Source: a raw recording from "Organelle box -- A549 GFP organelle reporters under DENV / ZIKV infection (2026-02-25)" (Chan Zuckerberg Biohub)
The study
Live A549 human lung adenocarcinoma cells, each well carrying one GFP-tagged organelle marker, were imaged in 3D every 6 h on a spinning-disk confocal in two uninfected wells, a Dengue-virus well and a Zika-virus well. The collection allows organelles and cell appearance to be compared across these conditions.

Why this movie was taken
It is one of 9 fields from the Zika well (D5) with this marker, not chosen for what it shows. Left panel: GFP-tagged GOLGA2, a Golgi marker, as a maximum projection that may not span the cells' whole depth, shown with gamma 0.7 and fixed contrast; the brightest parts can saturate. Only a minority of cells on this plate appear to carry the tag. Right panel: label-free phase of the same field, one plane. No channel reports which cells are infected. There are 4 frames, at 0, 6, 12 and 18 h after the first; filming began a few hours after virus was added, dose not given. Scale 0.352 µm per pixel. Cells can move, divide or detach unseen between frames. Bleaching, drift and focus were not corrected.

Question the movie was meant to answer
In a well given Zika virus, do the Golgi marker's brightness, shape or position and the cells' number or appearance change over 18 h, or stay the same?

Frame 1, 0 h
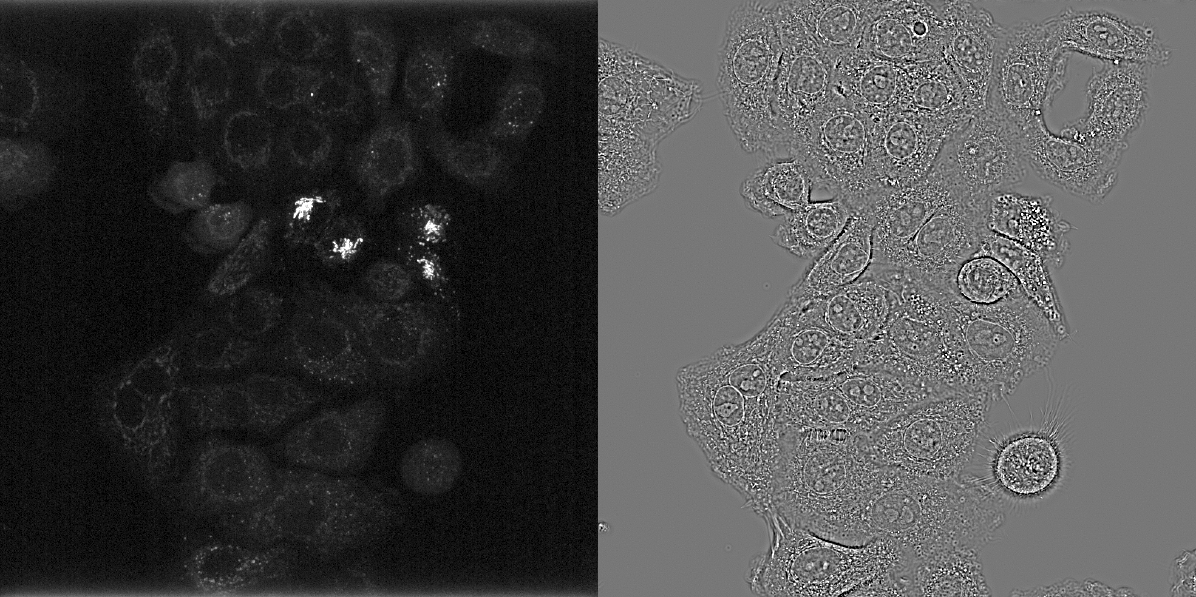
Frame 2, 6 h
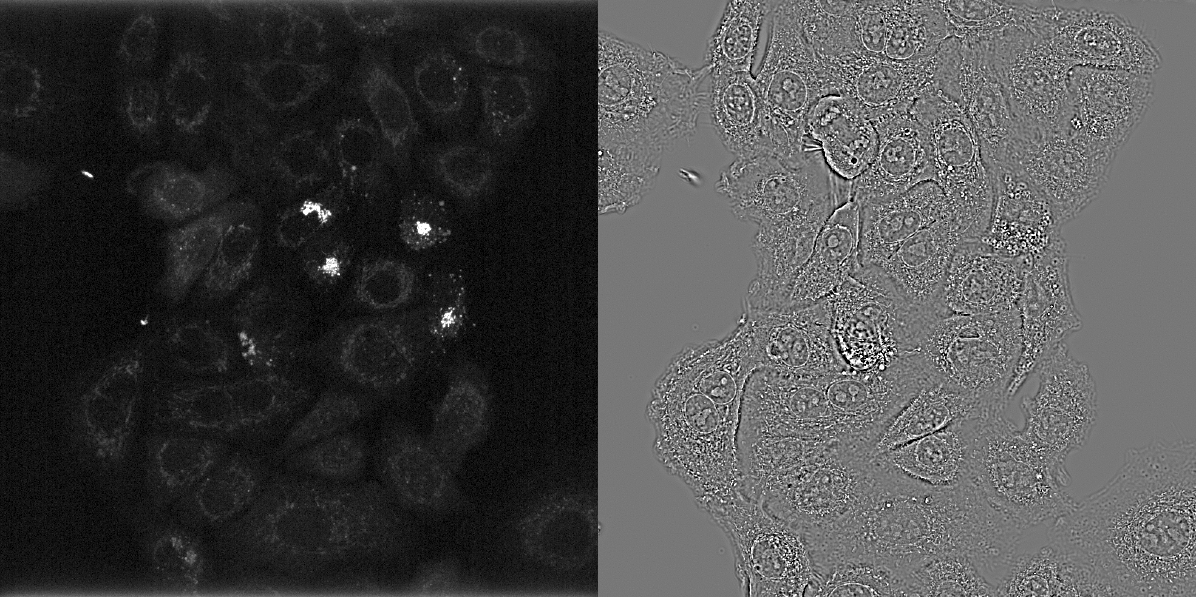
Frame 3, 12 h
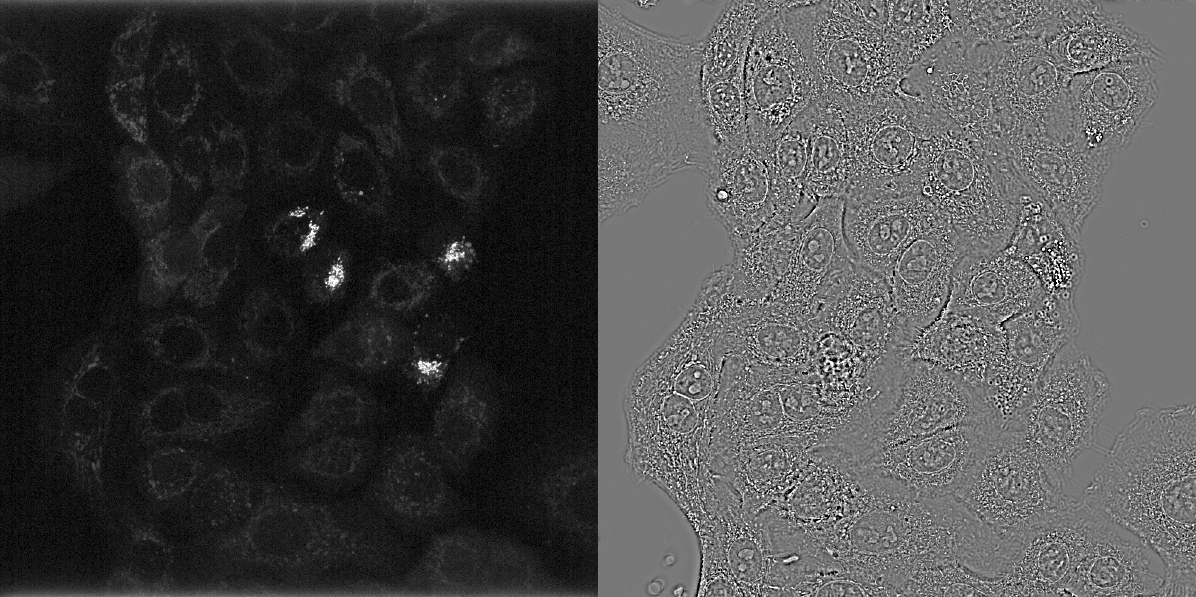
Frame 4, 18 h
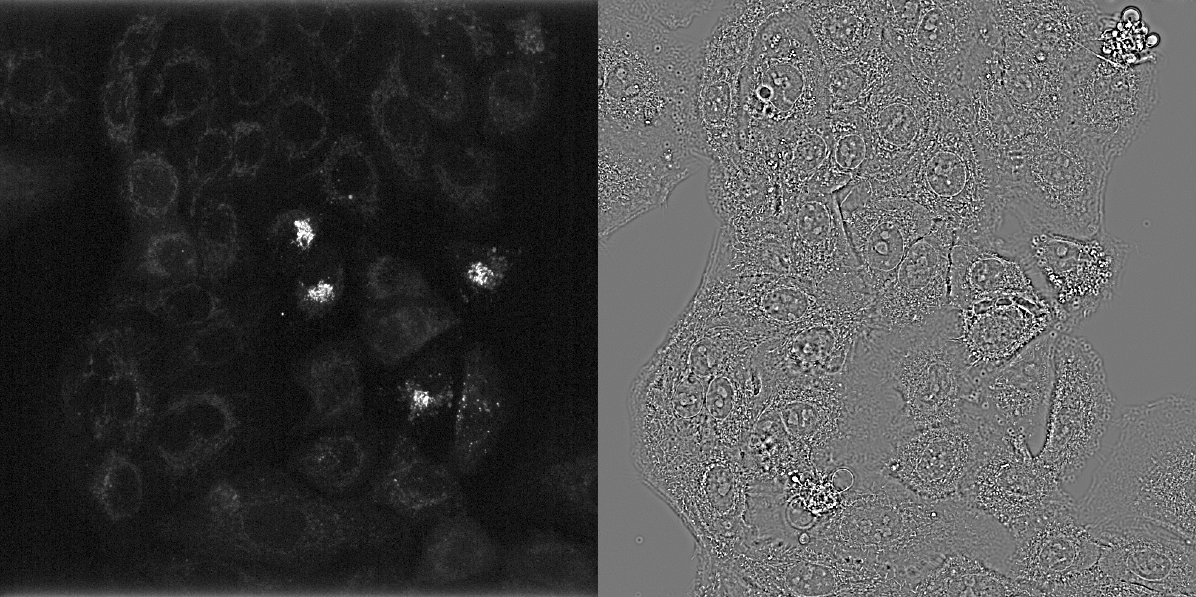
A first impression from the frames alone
A granular body with clumped marker signal appears, loses the signal, and leaves inclusions beside an intact nucleus. Seen: no coarse body lies here at 0 h. At 6 h a densely granular body carries clumped signal, dimmer than the strong Golgi. At 12 h large rounded inclusions without that signal sit against an intact nucleus, and at 18 h smaller, flatter inclusions overlie a nucleated cell. Inference: a dying, weakly tagged cell may have been engulfed and digested by its neighbour, with GFP lost to acid or proteolysis, while the sheet stayed closed. Alternatives are a living vacuolated cell that lost its Golgi signal, or lysosomal autofluorescence that left the imaged depth. Identity between frames is not certain. Uptake of apoptotic cells by airway epithelium is known from other work. If it happens here, infected cells could be cleared between frames and a Golgi survey would miss them.

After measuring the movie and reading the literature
Coarse body loses green signal among lung cells
In one Zika-well movie, a coarse body with clumped green signal appears in a sheet of lung cells, loses the signal within 6 h and leaves inclusions by a nucleus; it may be a dying cell taken up by neighbours, a known behaviour, but uptake was not tested.

Tests that would show uptake cannot be run on these files: there is no membrane, lysosome, death or virus marker, no z-stack and no imaging between 6 h frames. One test that could be run went against the digestion story. If green signal were lost because a neighbour digests the corpse, bodies still plainly compact should keep it. They need not: a blebbed body in ZIKV_6 drops from 45.2 to 1.9, and one in DENV_7 from 44.4 to 3.0, while each remains compact.

What is seen is sound for one body in the main movie. Nothing coarse lies at the site at 0 h. At 6 h there is a rough, sharp-edged body with an unsaturated green clump, summing to 53 against 128-223 for strongly tagged Golgi. At 12 h the same size of disc has fallen from 43.6 to 0.4, and coarse inclusions sit by an intact nucleus. At 18 h finer inclusions overlap a nucleus-like oval. The four strong Golgi are present throughout, so whole-field bleaching or focus loss is unlikely. A maximum projection of limited depth and a single phase plane could still make material seem to vanish, or to be inside a cell when it lies over it.

Of four comparison bodies with green clumps in the two other infected movies, three lost over 80% of the signal by 18 h and one kept about two thirds. Two other coarse bodies had almost none to lose. Three uninfected movies held no clear case, but one held a small residue and living granular tagged cells. Local loss of a green blob between frames is about as common in uninfected movies (6 of 39 steps) as in infected ones (5 of 33), largely because cells move. Loss of signal by itself is therefore not a mark of infection or death. With one well per condition, virus dependence is untested.

Uptake by neighbours remains the leading reading at about 50%, resting on the material's position and change of form. A corpse lying over the sheet (25%) and a living granular cell (20%) remain open; the normal nucleus adjoining the body at 6 h favours the latter. Whether the green is weak Golgi tag or autofluorescence is unknown.

The nearest opened paper shows infected gut epithelial cells engulfed by neighbours in newborn mice; airway epithelium ingesting apoptotic cells is also known. What is left as new is a possible, unproven example in virus-exposed A549 cells.

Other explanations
1. Corpse over or under the sheet without uptake, losing signal or leaving the imaged depth: about 25%. For: ZIKV_6 A and DENV_7 C lose signal while still compact; single phase plane. Against: the main body's material becomes fine and lies at a nucleus at 12 and 18 h.
2. One living granular cell that rounds, loses its clump and flattens: about 20%. For: a normal nucleus adjoins the body at 6 h; living coarse-granular tagged cells are plain in uninfected2_1. A strong green blob also has under 25% or under a quarter-equivalent signal left within 60 px one frame later in 6 of the 39 uninfected blob-steps flagged in a check, mostly explicable by movement or rounding, so local loss over 6 h is not rare. Against: the coarse material stays at the site, unlike a cell that walks away.
3. Different objects linked by chance: about 5%. For: 6 h gaps and cell movement; the 18 h link is weakest. Against: no other body this coarse nearby.
4. Bleaching, focus or display: under 2% as a whole-field effect. Local loss through limited projection depth is included in rival 1.

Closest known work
Nearest opened: PMC10837083 (passages): neighbouring gut epithelial cells engulf Salmonella-infected and uninfected dying cells in newborn mice. Same: epithelial neighbours, infection. Differs: bacterium, gut, fixed tissue with death and lysosome markers.
PMC7448217 (opened, passages): airway epithelial cells ingest apoptotic cells. Differs: prepared apoptotic cells, no virus.
PMC6796833 (opened, passages): NIH3T3 cells engulf dying peers. Differs: fibroblasts, induced death.
PMC5743670 (opened, passages): review of uptake of pathogen-infected cells, epithelial eaters named.
PMC7349056 (opened, passages): Zika in A549 gives shrinkage, blebbing and apoptosis without RIG-I; wild-type cells were largely protected at low dose. Differs: no uptake in passages read.
PMC6695441 (not opened, abstract): non-professional phagocytosis in 21 normal cell lines.
LEFT AS NEW: only a possible example in A549 under Zika or Dengue, unproven here.

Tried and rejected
- Signal loss as a sign of digestion: rejected; it also occurs in bodies still compact (ZIKV_6 A, DENV_7 C).
- Signal loss as specific to infected wells: not supported. Flagged local losses are 5 of 33 blob-steps in infected movies and 6 of 39 in uninfected ones. The measure mixes corpses, debris and living cells that moved.
- My earlier statement that living tagged cells generally keep their Golgi through all frames: narrowed to the four strong Golgi in the main movie.
- Random-disc noise test: the clump's 113 pixels only reach about the 95th percentile, because tagged Golgi fill the tail; not usable as significance.
- Phase registration: implausible shifts. Rough-region counts: mix bodies with living granular cells.
- Folder 'other2', not opened with the tool, was read once in a check and is left out of all counts.

